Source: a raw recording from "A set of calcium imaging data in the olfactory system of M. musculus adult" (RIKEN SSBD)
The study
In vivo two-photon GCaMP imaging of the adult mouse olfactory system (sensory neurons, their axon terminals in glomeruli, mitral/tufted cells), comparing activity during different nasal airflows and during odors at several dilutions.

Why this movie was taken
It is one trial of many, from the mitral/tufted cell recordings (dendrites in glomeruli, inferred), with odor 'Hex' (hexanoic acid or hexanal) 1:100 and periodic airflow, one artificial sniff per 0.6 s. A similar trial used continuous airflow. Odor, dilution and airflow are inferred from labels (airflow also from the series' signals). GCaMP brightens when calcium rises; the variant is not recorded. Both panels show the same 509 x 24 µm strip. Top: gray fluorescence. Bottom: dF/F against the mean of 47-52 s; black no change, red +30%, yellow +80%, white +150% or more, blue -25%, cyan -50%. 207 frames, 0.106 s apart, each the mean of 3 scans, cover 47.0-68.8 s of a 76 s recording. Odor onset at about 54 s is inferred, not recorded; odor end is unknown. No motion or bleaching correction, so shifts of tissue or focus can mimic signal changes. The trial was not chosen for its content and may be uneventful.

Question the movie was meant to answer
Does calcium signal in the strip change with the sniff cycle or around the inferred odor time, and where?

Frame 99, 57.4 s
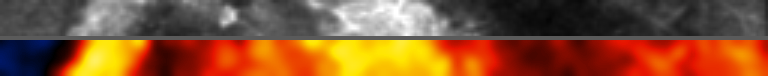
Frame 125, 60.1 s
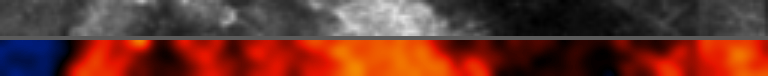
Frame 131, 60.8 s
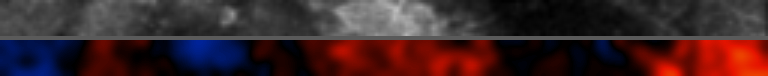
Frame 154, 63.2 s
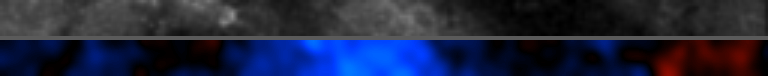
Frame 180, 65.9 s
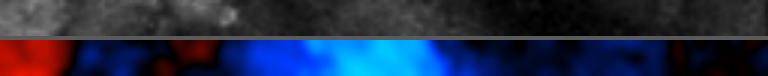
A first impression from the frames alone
Sniff timing of the main glomerulus shifts by about half a cycle as Hex drive collapses. Seen: before odor the main glomerulus and end neuropil rose roughly alternately. From about 61 s the main glomerulus peaks at about 61.1, 61.7, 62.3 and 62.9 s, together with the end neuropil, until the rhythm fades near 65 s. The neighbour keeps its old timing, so the clock and sampling did not change. Inference: clean-air pulses may now suppress tufts still held up by odor, or remaining odor may desorb and reach receptors in the gap between pulses. One glomerulus could then report airflow with opposite sign depending on recent odor.

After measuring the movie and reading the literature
Sniff response flips timing after odor ends
In one mouse olfactory-bulb recording, the brightest glomerulus brightened with each artificial sniff before and during an odor, but in all five sniff cycles measured after the odor response ended its timing was shifted by almost half a cycle, while a neighbouring glomerulus kept its timing.

The cause of this effect cannot be tested here: there is no airflow trace, odor trace, sensory-terminal recording or repeat of the trial. What follows is one trial in one strip.

Mitral and tufted cell dendrites follow a 0.6 s artificial sniff. The large central glomerulus peaks at 0.05 s in the cycle before odor and 0.03 s during it. After the odor response ends (the neighbour's last odor peak is at 60.3 s), it peaks at 0.31 s. The shift of 0.25-0.27 s is seen in 5 of 5 cycles from 61.2 to 63.6 s and in 0 of 11 before and 0 of 8 during odor. All 394 central pixels rhythmic in both epochs shift. The neighbouring glomerulus is a clean clock: 0.142, 0.137, 0.141 s, 0 of 5 cycles and 0 of 140 pixels shifted.

The shift also occurs in the flank, far end and weak middle region, but not everywhere: the strip right of the glomerulus is mixed, and the far end had already changed phase during odor. The left-end neuropil, the first reader's reference, was weak before odor and moved slightly itself. Motion, detrending and averaging do not produce the effect. Bleed-through cannot explain the central signal, but may contribute to the middle region.

The mechanism is inferred. The after-odor tail lasts about five times longer under pulsed than continuous airflow: 1.7-1.9 against about 0.35 s. This favours leftover odor that clean sniffs wash away and pauses restore, about 40%. The inverted rhythm in the central glomerulus shrinks with the remaining signal, which fits washout and activity-scaled inhibition equally. Against washout, the middle region stays inverted in 8 of 8 late cycles without clear residual signal, and the centre stays inverted below its pre-odor mean. Sniff-driven inhibition is therefore a close rival, about 35%; latency changes and hardware remain. The first reader named both leading ideas.

The likely source, Iwata, Kiyonari and Imai 2017, could not be read. The nearest paper opened, PMC6597857, reports phasic suppression by clean-air inhalation when ongoing activity is high; PMC8059884 attributes glutamate dips to clean air. What is left as new is one glomerulus changing near-opposite phase after odor while its neighbour does not. The deciding test is the same protocol in sensory neuron terminals: inversion there would favour washout, its absence bulb inhibition.

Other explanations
1. Sniff-locked synaptic inhibition of persistent after-odor activity, with ordinary airflow excitation lost (about 35%). For: middle region stays inverted without clear residual signal, left neuropil shares that phase, clean-air phasic suppression is published, and amplitude scaling fits it too. Against: does not itself explain the roughly five times longer tail under pulsed flow.
2. Longer latency at falling odor concentration, a true delay (about 10%). For: lag of about 0.05 s in the two cycles before the jump. Against: phase then stays at 0.30-0.33 s while the signal falls fourfold; far end goes 0.52 to 0.32 s.
3. Delivery hardware or free breathing (about 13%). Not excludable without traces; the unchanged neighbour argues against a changed airflow clock.
4. Image artefact (about 2%). See tried_and_rejected.

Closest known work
Nearest: PMC6597857 (opened by keyword). Artificial inhalation with GCaMP; 21 of 231 superficial tufted and 2 of 89 mitral cells show phasic suppression by inhalation of clean air, visible only with high ongoing activity; incomplete odor clearance is noted. Same: sign and dependence on activity. Left as new: the same glomerulus excited in phase before odor and shifted near half a cycle after it, with an unaffected neighbour.
PMC8059884 (opened): inhalation occasionally lowers glomerular glutamate, attributed to clean air; prolonged tails after offset. Differs: no phase compared before and after odor.
PMC7378796 (opened): sniff locking and phase shift during odor. Differs: nothing after odor in passages read.
PMC6397952 (opened): responses to concentration decrements. Differs: spike count per sniff.
PMC5179112 (opened): model, periglomerular inhibition shifts mitral phase. Differs: simulation.
PMC3610170 (opened): offset responses from sniff bursts. Differs: no inversion.
PMC9008203, PMC3027679, PMC4672005, PMC12506969: opened by keyword, no such effect in passages read.

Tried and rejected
Clock mismatch: period before odor 0.600 s, neighbour phase constant. Detrending: fixed-phase simulations stay at 0.04 s. Averaging of 3 scans: simulated phases 0.05 and 0.31 s come back as 0.018 and 0.276 s, the same offset, so averaging cannot make the shift. The strip is a 24 um wide single recording, not a projection; the 47-68.8 s excerpt contains the whole transition, but raw scans, later recovery and motion correction are missing. Contrast mapping and gamma were inverted before fitting; saturation at most 1.6% of pixels per frame, no duplicate frames, motion at the sniff period at most 0.05 px. Bleed from left neuropil: too small for main (2.6 against 5.9), but possible for the weak middle region (1.9). Return of main to its old phase at 65.5-68.8 s (0.11 s) not claimed: amplitude 0.54. One decay fit (continuous, main, from 61.3 s) failed.

